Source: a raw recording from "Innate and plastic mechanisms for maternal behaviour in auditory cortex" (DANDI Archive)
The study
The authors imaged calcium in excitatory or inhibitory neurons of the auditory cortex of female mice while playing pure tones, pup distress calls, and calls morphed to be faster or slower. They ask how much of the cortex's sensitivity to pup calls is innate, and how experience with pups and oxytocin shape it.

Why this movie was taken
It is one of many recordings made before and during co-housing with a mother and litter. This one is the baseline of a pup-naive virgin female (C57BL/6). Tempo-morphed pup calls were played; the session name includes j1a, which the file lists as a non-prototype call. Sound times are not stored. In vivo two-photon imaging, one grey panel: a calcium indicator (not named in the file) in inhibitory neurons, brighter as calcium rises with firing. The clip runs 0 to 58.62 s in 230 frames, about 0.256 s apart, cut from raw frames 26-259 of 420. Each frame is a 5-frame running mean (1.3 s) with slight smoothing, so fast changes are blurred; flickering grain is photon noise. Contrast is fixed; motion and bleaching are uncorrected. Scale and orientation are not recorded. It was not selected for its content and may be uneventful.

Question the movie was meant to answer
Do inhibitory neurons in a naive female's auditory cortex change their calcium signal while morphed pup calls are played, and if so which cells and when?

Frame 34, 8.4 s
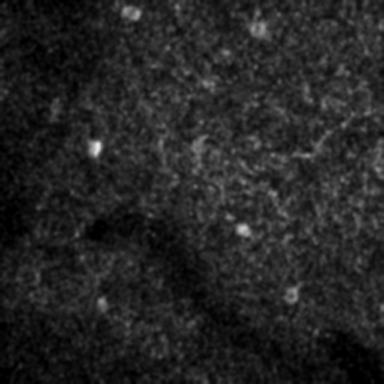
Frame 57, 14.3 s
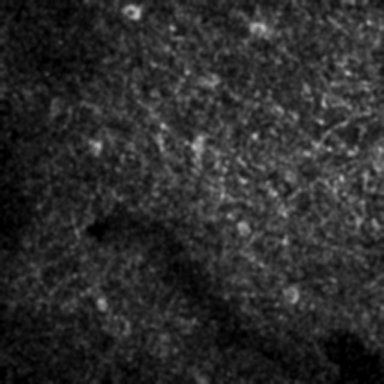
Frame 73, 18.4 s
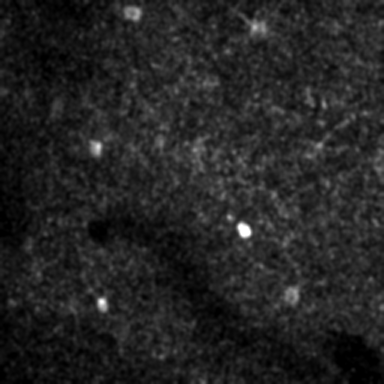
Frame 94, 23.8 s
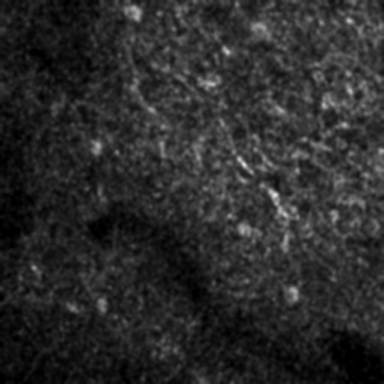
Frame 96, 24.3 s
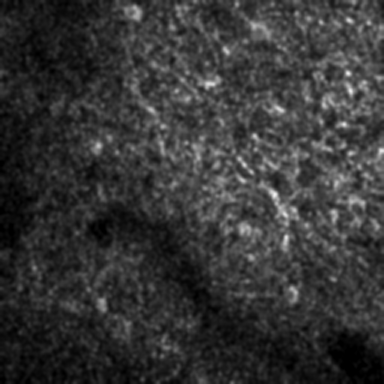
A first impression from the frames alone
The compact interneuron has a bright phase after each of the first five neurite waves, so it may be locked to the 10 s cycle in antiphase with the neuropil. Seen: the soma is clearer and brighter at about 8.2-11.5, 18-20, 29.4-31, 39.4-43.5 and 49-50 s, and faint during the neurite brightening in between. The bright phases begin about 4-5 s after neuropil onsets near 3.6, 13.8, 24.1, 34.3 and 45.3 s. The summary counted the 24 s wave as having no burst, but a modest bright phase does follow at 29.4-29.9 s. The clip ends about 4 s after the last onset, so that wave is not a fair exception. Inference: a late or offset response to a periodic sound, rebound after inhibition, or a periodic depth change. Amplitude varies a lot, from modest to saturated, so a cycle-locked cell with variable gain fits better than occasional random bursts. A pure contrast effect of the surrounding haze does not explain the saturated phases.

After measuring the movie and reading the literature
Brain cell sometimes flares between waves of background
In a mouse hearing pup calls, one inhibitory nerve cell flared strongly after three of five regular brightenings of the surrounding fibres, weakly after one and not clearly after another, too few repeats to show that it keeps time with them.

Tests this claim needs most could not be run: there are no sound times, and 190 of the 420 raw frames lie outside the clip. The timing claim also failed correction for choosing one cell among eleven, except in one setting described below.

The calcium signal of the fine processes filling this field rises and falls regularly. Its spectral peak is 10.28 s, and folding is best at 40 frames (10.24 s), beyond any of 2000 shuffles. This suggests, but does not show, that the waves follow the sound schedule.

Does one compact inhibitory cell fire in the gaps? Strong bursts follow 3 of 5 waves, at 18-20, 39-44 and 49-50 s (z 8-12), and persist with no neuropil subtraction at all (z 4.7-7.3). A rise at 8-11.5 s is weak (z 1.0-2.6). The claimed phase at 29.4 s is absent: the soma (895) is dimmer than during the preceding wave (1073) and stands out only because its surroundings darkened. Its faintness during waves is likewise contrast; raw brightness is uncorrelated with the neuropil (r = -0.03).

The three strong bursts begin 3.0-5.4 s after a wave, which chance placement would give about 4% of the time. Three of this cell's four threshold crossings lie in that gap, against 2 of 16 in ten other cells, and single-cell rank tests favour locking. Against this, all seven rises together show no phase preference (p = 0.11), the cell fails the 40-frame test (p = 0.08-0.09), and at its fitted neuropil share of 0.77 no family-wise test is significant (p 0.07-0.85). One setting does reach p < 0.01: full subtraction, ranks, movement frames removed. Full subtraction builds antiphase into the trace, so I do not rely on it.

Processing could have shaped the pattern in part. The 1.3 s running mean blurs onsets and cannot create bursts 1-4 s long; fixed contrast saturates them; the excerpt leaves five cycles. The largest burst coincides with movement of over 4 pixels that dims other cells, and its notch is probably the cell leaving the plane. The 49 s burst has no such movement.

Across five other movies, lagged cells occur at chance (6 of 100), and none has this rhythm.

Best account: an irregularly active interneuron over a rhythmic field (about 55%); a cycle-locked cell with variable gain remains possible (about 27%). Cause is untested. The source paper could not be opened. The nearest opened paper, PMC5519560, already reports regular neuropil beside less reliable somata in visual cortex; what would be new is only this one cell's timing.

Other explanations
1. Cycle-locked (possibly sound-locked) cell with variable gain, about 27%. For: four chosen onsets at raw-frame phase 18-23 of 40; single-cell rank tests; file lengths 420, 820, 1220 and 2020 all equal 20+40N, suggesting a 40-frame trial (inference). Against: five cycles, one without a clear burst, off-phase rises, no family-wise support at the fitted neuropil fraction.
2. Movement or arousal as sole drive, about 13%. For: motion with somata masked is at the 85th and 90th percentile at 18.2 and 39.7 s. Against: 39th at 48.6 s, 78th at 7.9 s.
3. Depth change as the whole cause, about 5%. For: topL, L and R dim at 39-44 s while C and ring brighten, so that burst is confounded. Against: frame displacement at 18 and 49 s is below 1 px and other cells do not change together at 18-20 s.
4. Haze contrast: accounts for the 29.4 s phase and the 'faintness' during waves; rejected for the 18, 40 and 49 s bursts, which are present with no subtraction (z 6.9, 7.3, 4.7).
5. Rebound after inhibition: untestable; C shows no measurable suppression during waves.

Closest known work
NEAREST OPENED: PMC5519560 (passages): V1 neuropil responses are more reliable than those of nearby somata and do not simply sum local cell activity. Same: regular neuropil beside an unreliable soma. Differs: vision, putative pyramidal cells, no antiphase reported in the passages read. Left as new: only the timing of 3 bursts in 1 inhibitory cell, not established.
PMC9525174 (passages): auditory cortex cells, including interneurons, give sound-offset responses. Same: late/offset reading. Differs: noise bursts, spikes, much shorter times.
PMC4460767 (passages): VIP cells in A1 fire about 10 ms after PV cells; far too short for a 3-5 s lag.
PMC6751373 (passages): movement changes auditory cortex firing; its abstract says VIP cells are activated during movement in visual cortex and that movement engages a similar circuit in auditory cortex.
PMC8387235 (passages): same topic, co-housed virgins, photometry; no such cell in the passages read.
PMC6338468 (abstract only): neuropil bouts preceding somatic signals in striatal cholinergic interneurons; other region and class.

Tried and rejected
The bright spot next to the soma does not track it as a dendrite would (r = -0.02). The 29.4 s phase as a fifth burst was rejected (z -0.2 to 1.2). Display contrast alone cannot explain the three large bursts. Whole-field depth change as the cause of all bursts: only 39-44 s shows large displacement. A wider claim of antiphase interneurons: the top-right cell (27,259) and a faint cell at (107,55) are more anticorrelated than C (rank r -0.55 and -0.53), but the other movies are at chance. The strongest pro-locking statistic (family-wise p <0.01) was not relied on, because it vanishes when the neuropil fraction is the fitted 0.77 or the movement frames are kept.

